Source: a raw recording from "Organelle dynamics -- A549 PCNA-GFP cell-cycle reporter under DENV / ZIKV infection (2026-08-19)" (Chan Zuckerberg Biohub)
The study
Live A549 human lung adenocarcinoma cells, with PCNA endogenously tagged with GFP, were left uninfected or infected with Dengue or Zika virus at MOI 5 (70,000 cells seeded per well) and imaged in 3D on the mantis label-free and light-sheet microscope. The collection has 25 fields per condition, one well each, to follow a cell-cycle reporter during infection.

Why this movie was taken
It is one field of the uninfected control, well B2, not chosen for any event. Left: PCNA fluorescence (white), which reports DNA replication foci in S phase. Right: label-free phase of the same field, one plane. There are 67 frames, 30 min apart, from 5 to 38 h after the other wells were infected; no virus was added here. Scale 0.227 µm per pixel. The fluorescence is a projection that may not span the cells' whole depth, reduced in size, shown at fixed contrast with gamma 0.55; the brightest parts can saturate. Bleaching, drift and focus are uncorrected. Machine-predicted nucleus and membrane channels are not shown. Fields of one well can overlap, so they are not independent replicates.

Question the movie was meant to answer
Without virus, how do PCNA signal, cell division and cell appearance behave over this period, as a baseline for the infected wells?

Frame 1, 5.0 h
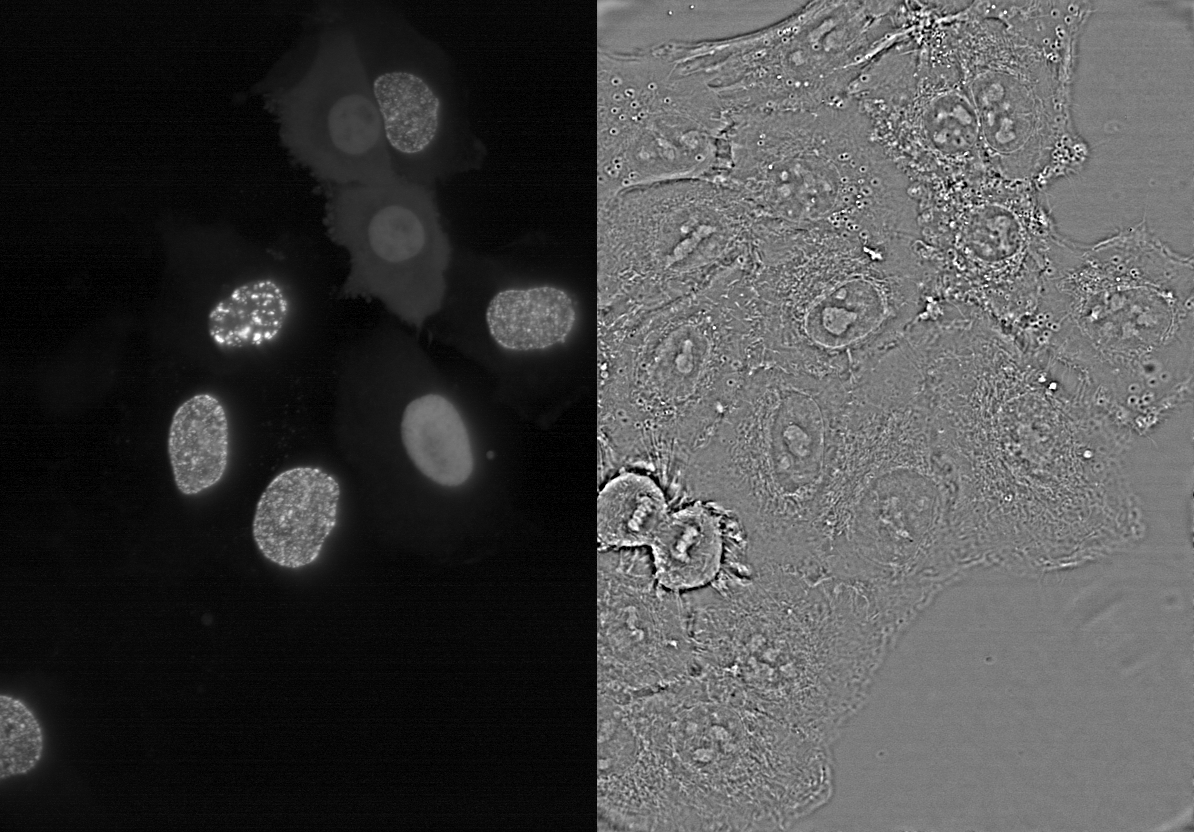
These are A549 lung adenocarcinoma cells growing as a flat epithelial sheet with open space at its edge, and the system being followed is their cell cycle. PCNA is the sliding clamp that holds DNA polymerase on its template. It is diffuse in the nucleoplasm outside S phase and, as other work shows, gathers at replication sites as many fine foci early in S, then perinuclear and perinucleolar ones, then a few coarse clusters late. Dengue and Zika could disturb this cycle, so these uninfected cells set the baseline.

The cells are cycling out of step. Five nuclei carry fine, dense foci, some with a bright rim, consistent with early to mid S. One holds large separate clumps and is probably finishing replication in late heterochromatin. A large nucleus with smooth, strong PCNA is not visibly replicating and may be in G2. Two adjacent cells have smaller, dim, smooth nuclei and PCNA also in the cytoplasm; they may be G1 sisters.

Division is under way too: at the left, two rounded, still-joined cells each hold a bar of condensed chromatin, indicating late anaphase or telophase. They and many flat neighbours show little or no PCNA-GFP, so the reporter probably marks only part of the population.

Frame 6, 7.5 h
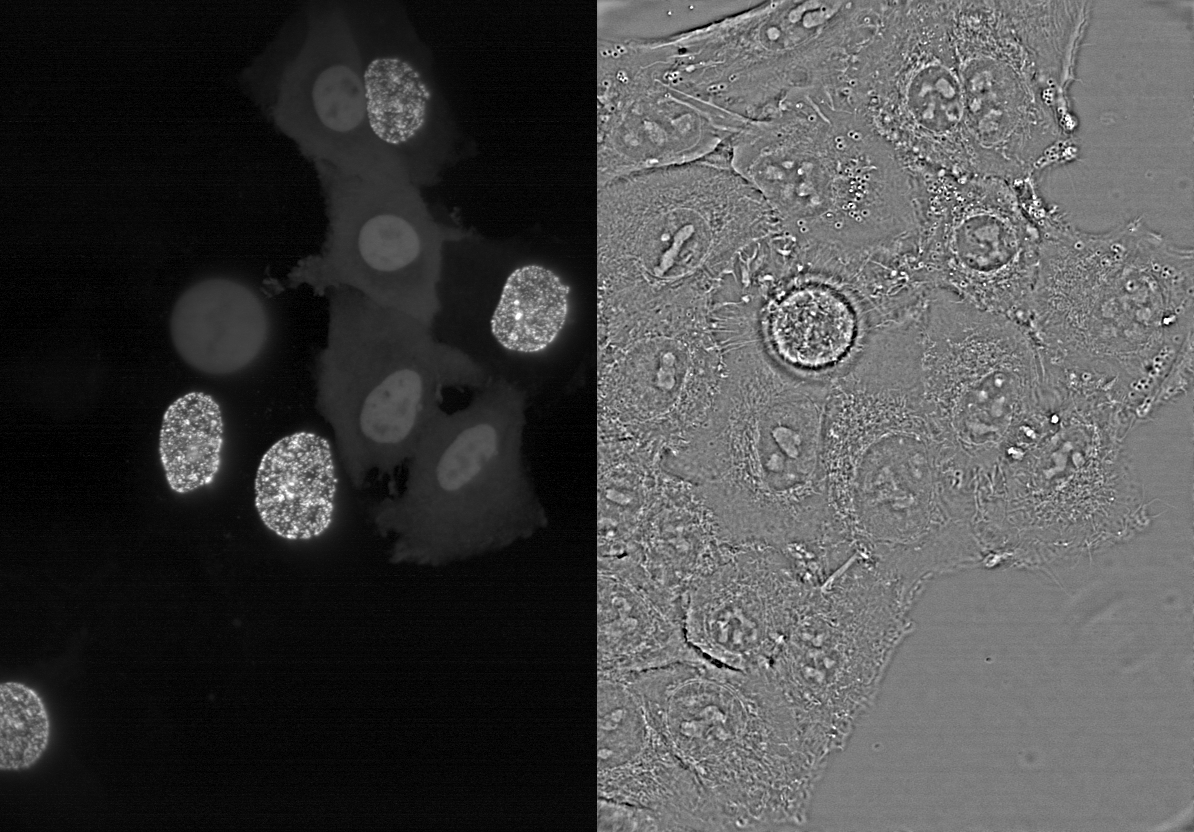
The late-replicating cell has run from the end of S phase into mitosis in about 2.5 h, confirming its staging. Its coarse PCNA clumps were gone by 5.5 h, leaving a few small peripheral foci, probably the last heterochromatin replicating. The nucleus was then nearly smooth, a short G2, and by 7.5 h the cell had rounded and PCNA filled it, so the nuclear envelope has broken down.

The presumed G2 cell really was in G2: it rounded by 5.5 h with a faint PCNA-poor bar, probably the metaphase plate, and two daughters were spreading by 6.0 h. They began with PCNA mostly cytoplasmic and re-concentrated it in their nuclei by 7.5 h, presumably by import through new envelopes. They now match the two dim cells above, supporting G1 there.

A cell without visible GFP also divided, near 6.0 h. The five S-phase nuclei keep replicating, with brighter, coarser foci, as expected if more clamps are loading at clustered sites.

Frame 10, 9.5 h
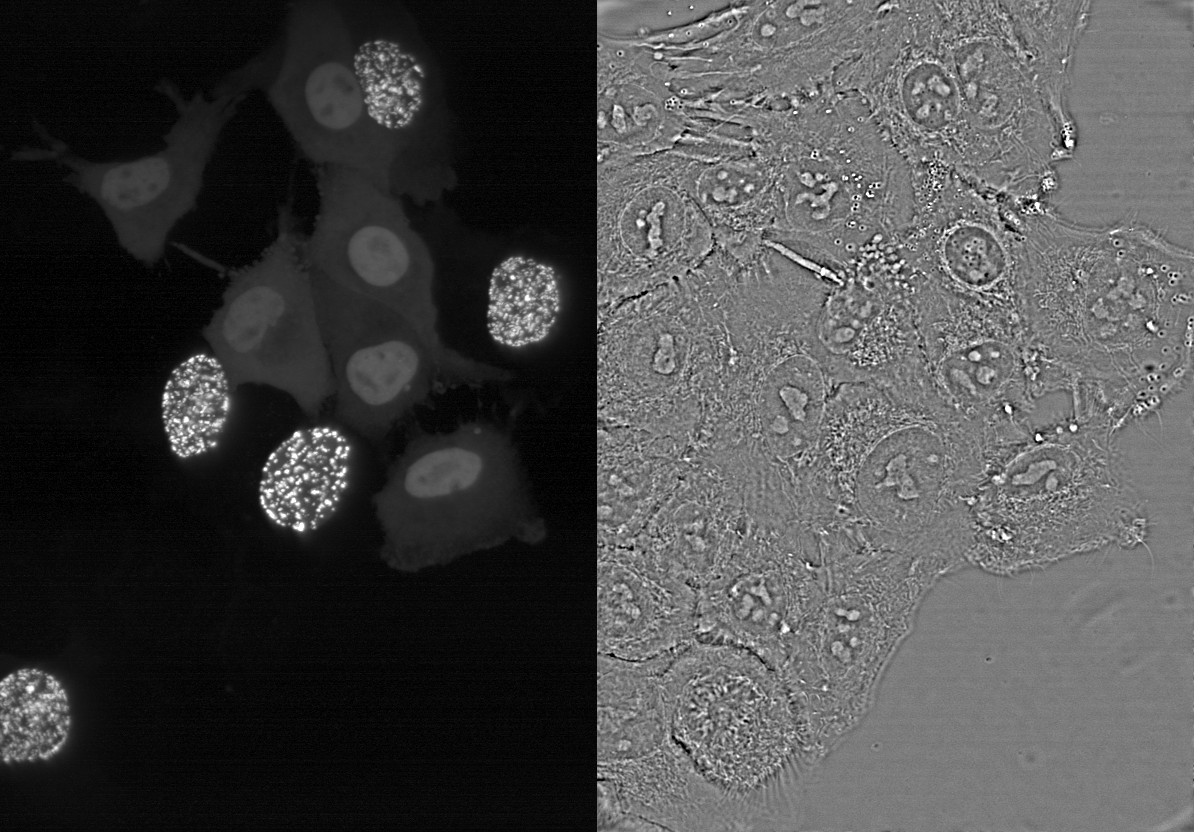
The cell that rounded by 7.5 h has completed division. Two daughters were already separating at 8.0 h with PCNA spread through each cell, and their edges stayed knobbly until about 8.5 h as they re-adhered. PCNA then built up in the nuclei over about an hour, sooner in one daughter, perhaps because the other was still thicker. By 9.5 h both are flat, with smooth nuclei and PCNA-poor nucleoli. This repeats the earlier division and fits import through rebuilt envelopes.

The five replicating nuclei advance together but not equally. Their foci become fewer, larger and better separated, most clearly in the nucleus below the new daughters, suggesting a move from mid toward late S as clustered heterochromatin replicates. The four older G1 cells show no foci, so none has visibly begun S phase.

Near the sheet's lower edge, a GFP-negative cell loses its distinct nucleoli between 9.0 and 9.5 h. Its nucleus turns coarsely granular, probably condensing chromatin in prophase or prometaphase.

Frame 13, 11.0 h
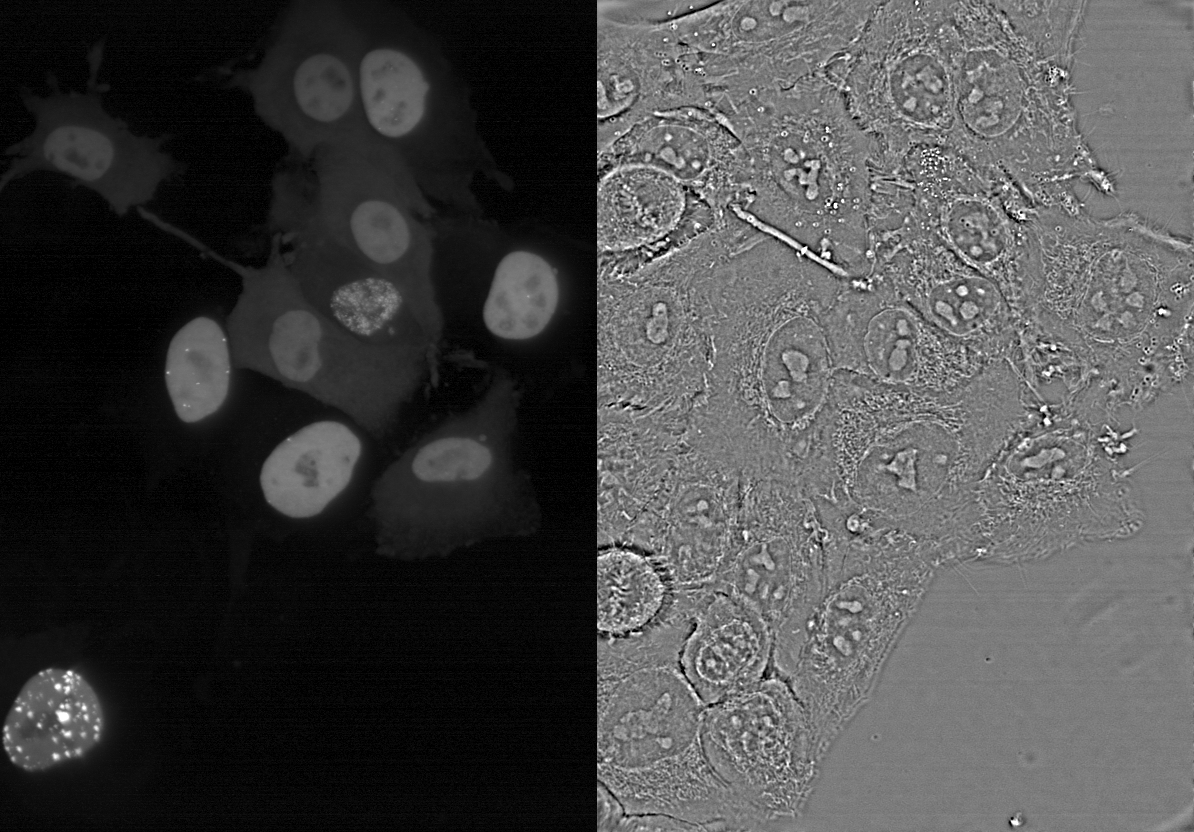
Four of the five replicating cells finish S phase within about 1.5 h, so the clamps unload and PCNA becomes diffuse. The nucleus below the daughters switches first, falling from dense foci to scattered points between 9.5 and 10.0 h. The left and top nuclei follow by 10.5 h, and the right one passes through sparse clumps to smooth by 11.0 h. A few peripheral points linger in some, probably the last heterochromatin. The nucleoplasm brightens as foci vanish, fitting release rather than PCNA loss. The lower-left nucleus lags, with coarse late-S clumps at 11.0 h.

One cell in the central group enters S: its smooth nucleus turns granular by 10.0 h and fills with fine foci by 10.5 h as clamps load at early origins. It is one of the two daughters born near 6.0 h, so its G1 lasted only about 4 h. Its sister, at the sheet's edge, is still smooth.

The GFP-negative cell near the sheet edge was indeed entering mitosis: it is two joined, rounded daughters at 10.0 h, spreading by 11.0 h. Two other GFP-negative cells at the left have rounded by 11.0 h, probably in early mitosis.

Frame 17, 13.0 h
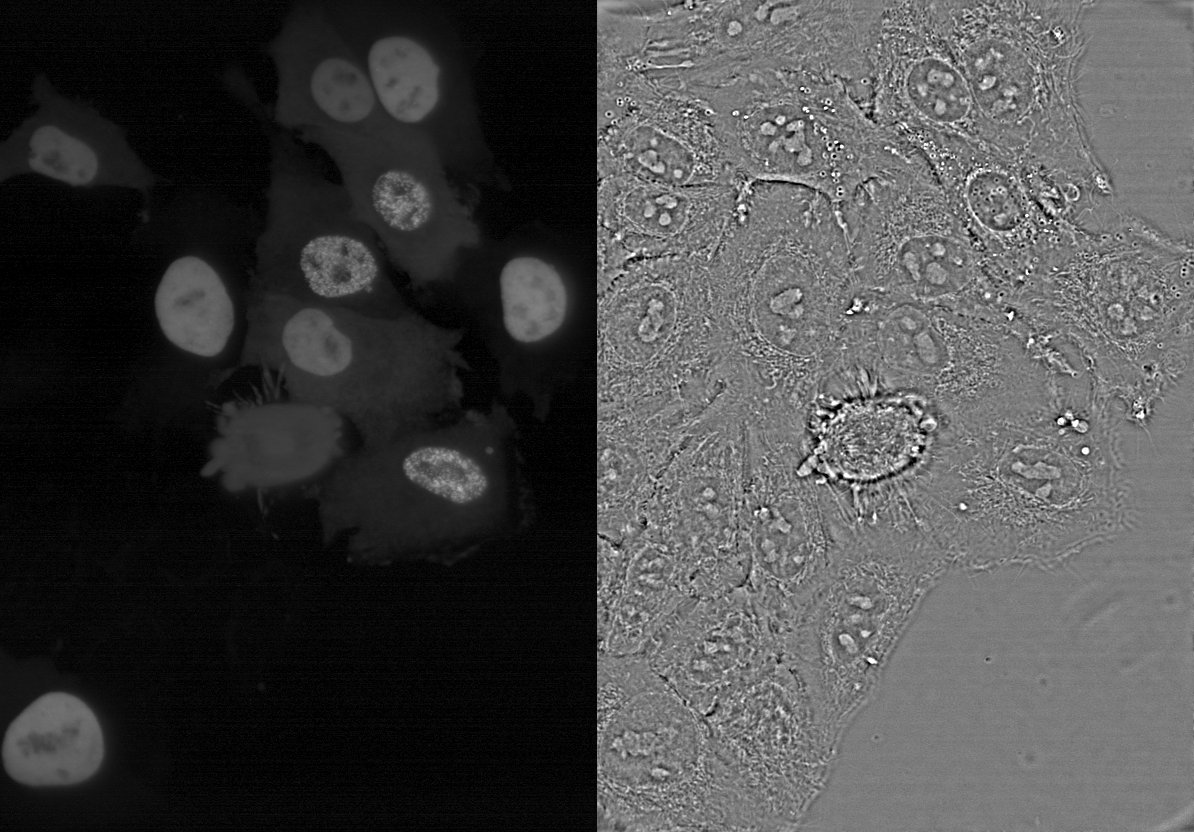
The first of the four cells to finish S phase now enters mitosis, about 2 to 2.5 h after its foci dispersed. PCNA stays in its nucleus at 12.0 h but fills the whole cell at 12.5 h, while the cell is still flat, so the nuclear envelope fails before rounding. By 13.0 h the cell has contracted and left retraction fibres on the substrate. The lower-left laggard lost its coarse clumps by 11.5 h, and it and the other three post-replicative cells now have smooth nuclei, consistent with G2.

Two more small-nucleus cells enter S. The upper central cell and the one at the sheet's edge turn faintly granular at 11.5 h and carry distinct fine foci by 12.0 to 12.5 h, as clamps load at early origins. The sheet-edge cell is the sister of the cell that started at about 10.0 h, so two cells born together near 6.0 h began S about 1.5 h apart, after G1 phases of roughly 4 and 5.5 h. The earlier starter is still full of foci. The other G1 cells remain smooth.

Both rounded GFP-negative cells at the left flattened by 12.0 h, probably having left mitosis, though daughter pairs are hard to trace at the field's edge.

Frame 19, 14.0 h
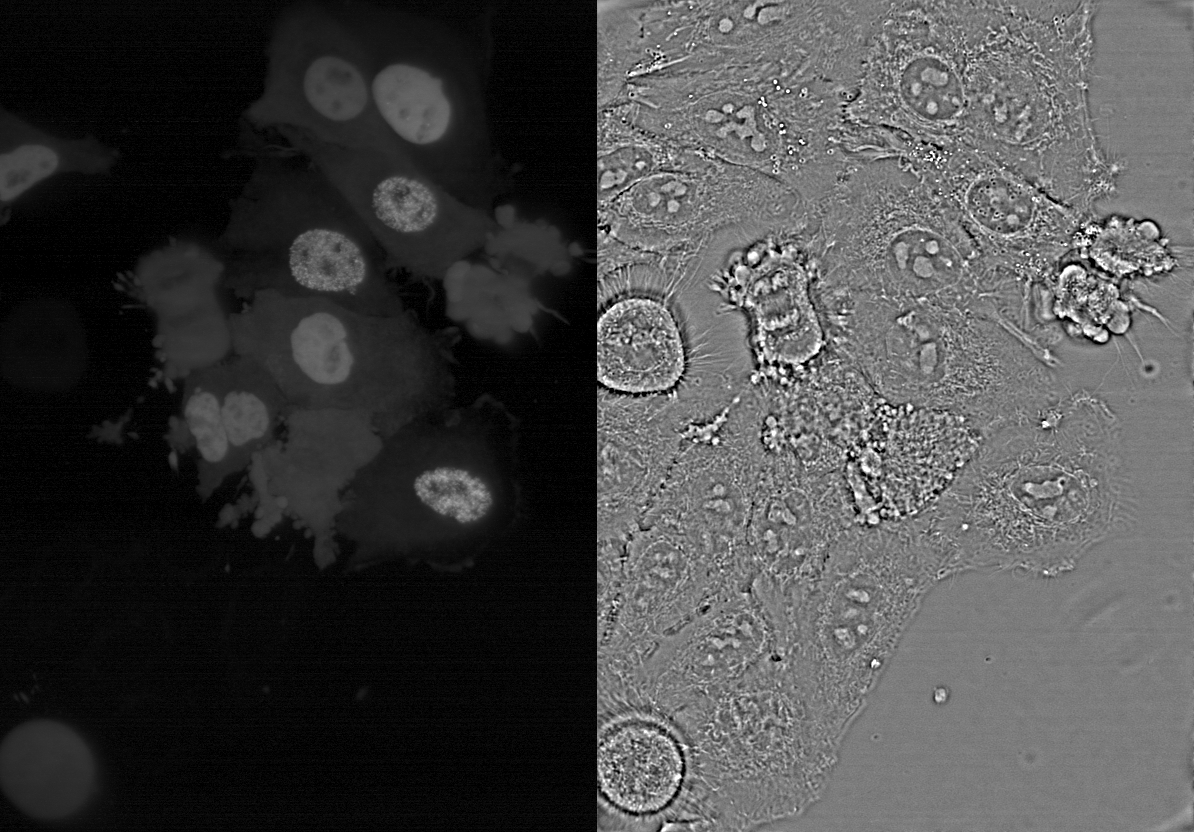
Three more of the cells that finished S phase together now enter mitosis, about 2 to 3 h after their foci dispersed, so G2 lasts a similar time in each. The right cell is fastest: its nucleus was intact at 13.0 h, PCNA filled the rounded cell at 13.5 h, and two blebbing daughters have formed by 14.0 h. The left cell leaks PCNA while flat at 13.5 h, then shows two separated chromosome bars, in anaphase. The lower-left laggard has rounded and is in early mitosis; the top cell remains in G2. A very dim reporter cell at the left edge has also rounded.

The earlier mitotic cell exits abnormally. Two adjacent nuclei regain PCNA in one lobe, while the neighbouring blebby lobe shows no nucleus concentrating it. Both chromosome sets may have landed on one side of an off-centre cleavage, or the other lobe may simply be rebuilding its nucleus later.

The three S-phase cells keep replicating, with the sheet-edge cell's foci coarsest.

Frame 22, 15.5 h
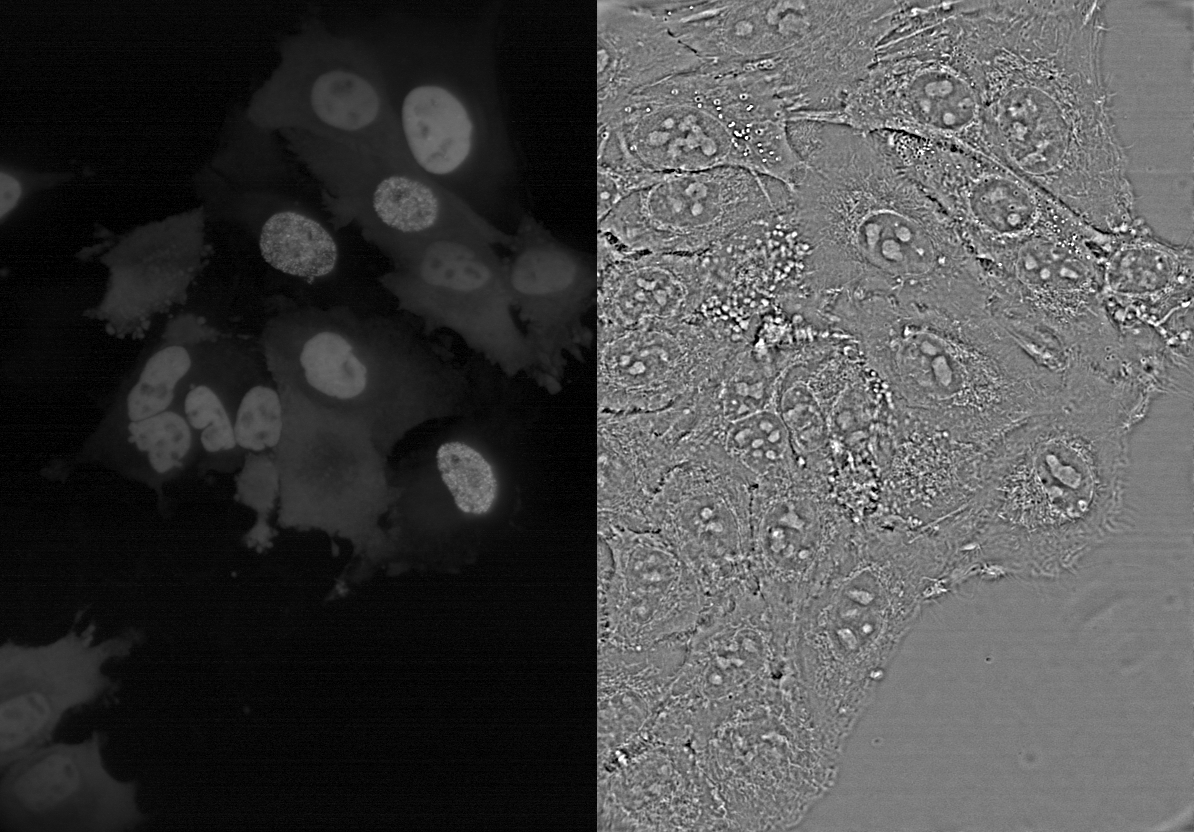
A second cell fails to share out its nuclei. The left anaphase cell rebuilds two nuclei side by side in its lower part by 14.5 to 15.0 h, while its upper lobe flattens with dim, diffuse PCNA and no visible nucleus. The earlier abnormal cell's granular lobe also still has none at 15.5 h, so slow rebuilding is now unlikely: each division probably left one binucleate cell and one nucleus-free cytoplast. Each also leaves a smaller nucleus-free fragment between nuclei and lobe. A membrane between the paired nuclei cannot be ruled out, because they touch and their cytoplasm holds little PCNA. An off-centre spindle or unstable, blebbing cortex could place the furrow beyond both chromosome sets. The cause is unknown, but virus is not required.

The right cell's daughters instead each regain one nucleus by 15.0 h. The lower-left laggard and the very dim cell also divide by 14.5 h; the laggard's daughters are slowly re-importing PCNA.

The top cell remains smooth and undivided about 5 h after its foci vanished, so G2 length varies more than I suggested. The three S-phase nuclei still replicate, without late clumps.

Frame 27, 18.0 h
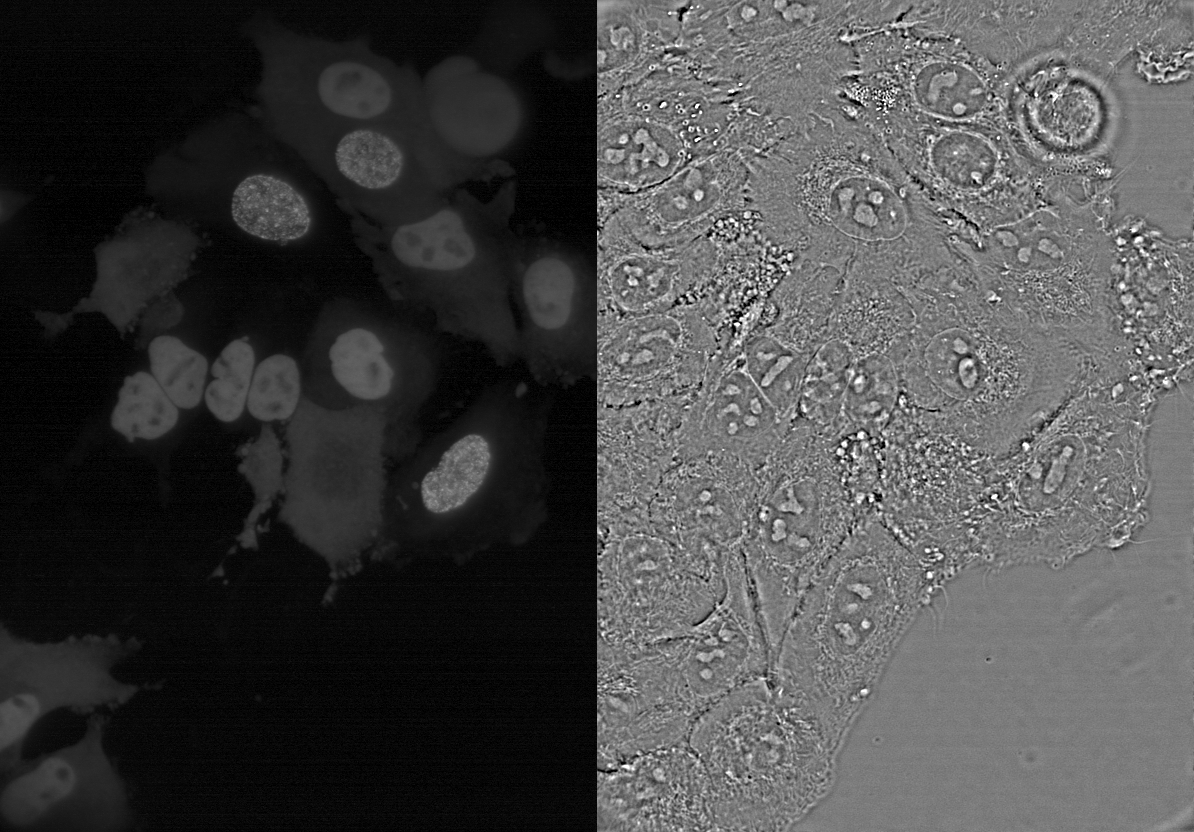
The last cell of the replicating cohort enters mitosis and then stays there. Its nucleus is intact at 16.0 h, but PCNA fills the contracting cell at 16.5 h, so its G2 lasted about 6 h, against 2 to 3 h in the others. It is still round and uncleaved at 18.0 h, at least 1.5 h after envelope breakdown, whereas the right cell produced daughters within about an hour. A delay at the spindle checkpoint is possible, but the chromosomes cannot be resolved here.

The two enucleate lobes still have no nucleus and hold dim, diffuse PCNA; the upper-left one is packed with vesicles. This strengthens the failed-partition reading. Their paired nuclei are smooth, with no replication foci.

The right cell's daughters and the laggard's daughters have brighter, more distinct nuclei, consistent with continued import and G1 growth. The three S-phase nuclei still replicate after 6 to 8 h, with more distinct bright foci in the upper-left one but no late clumps.

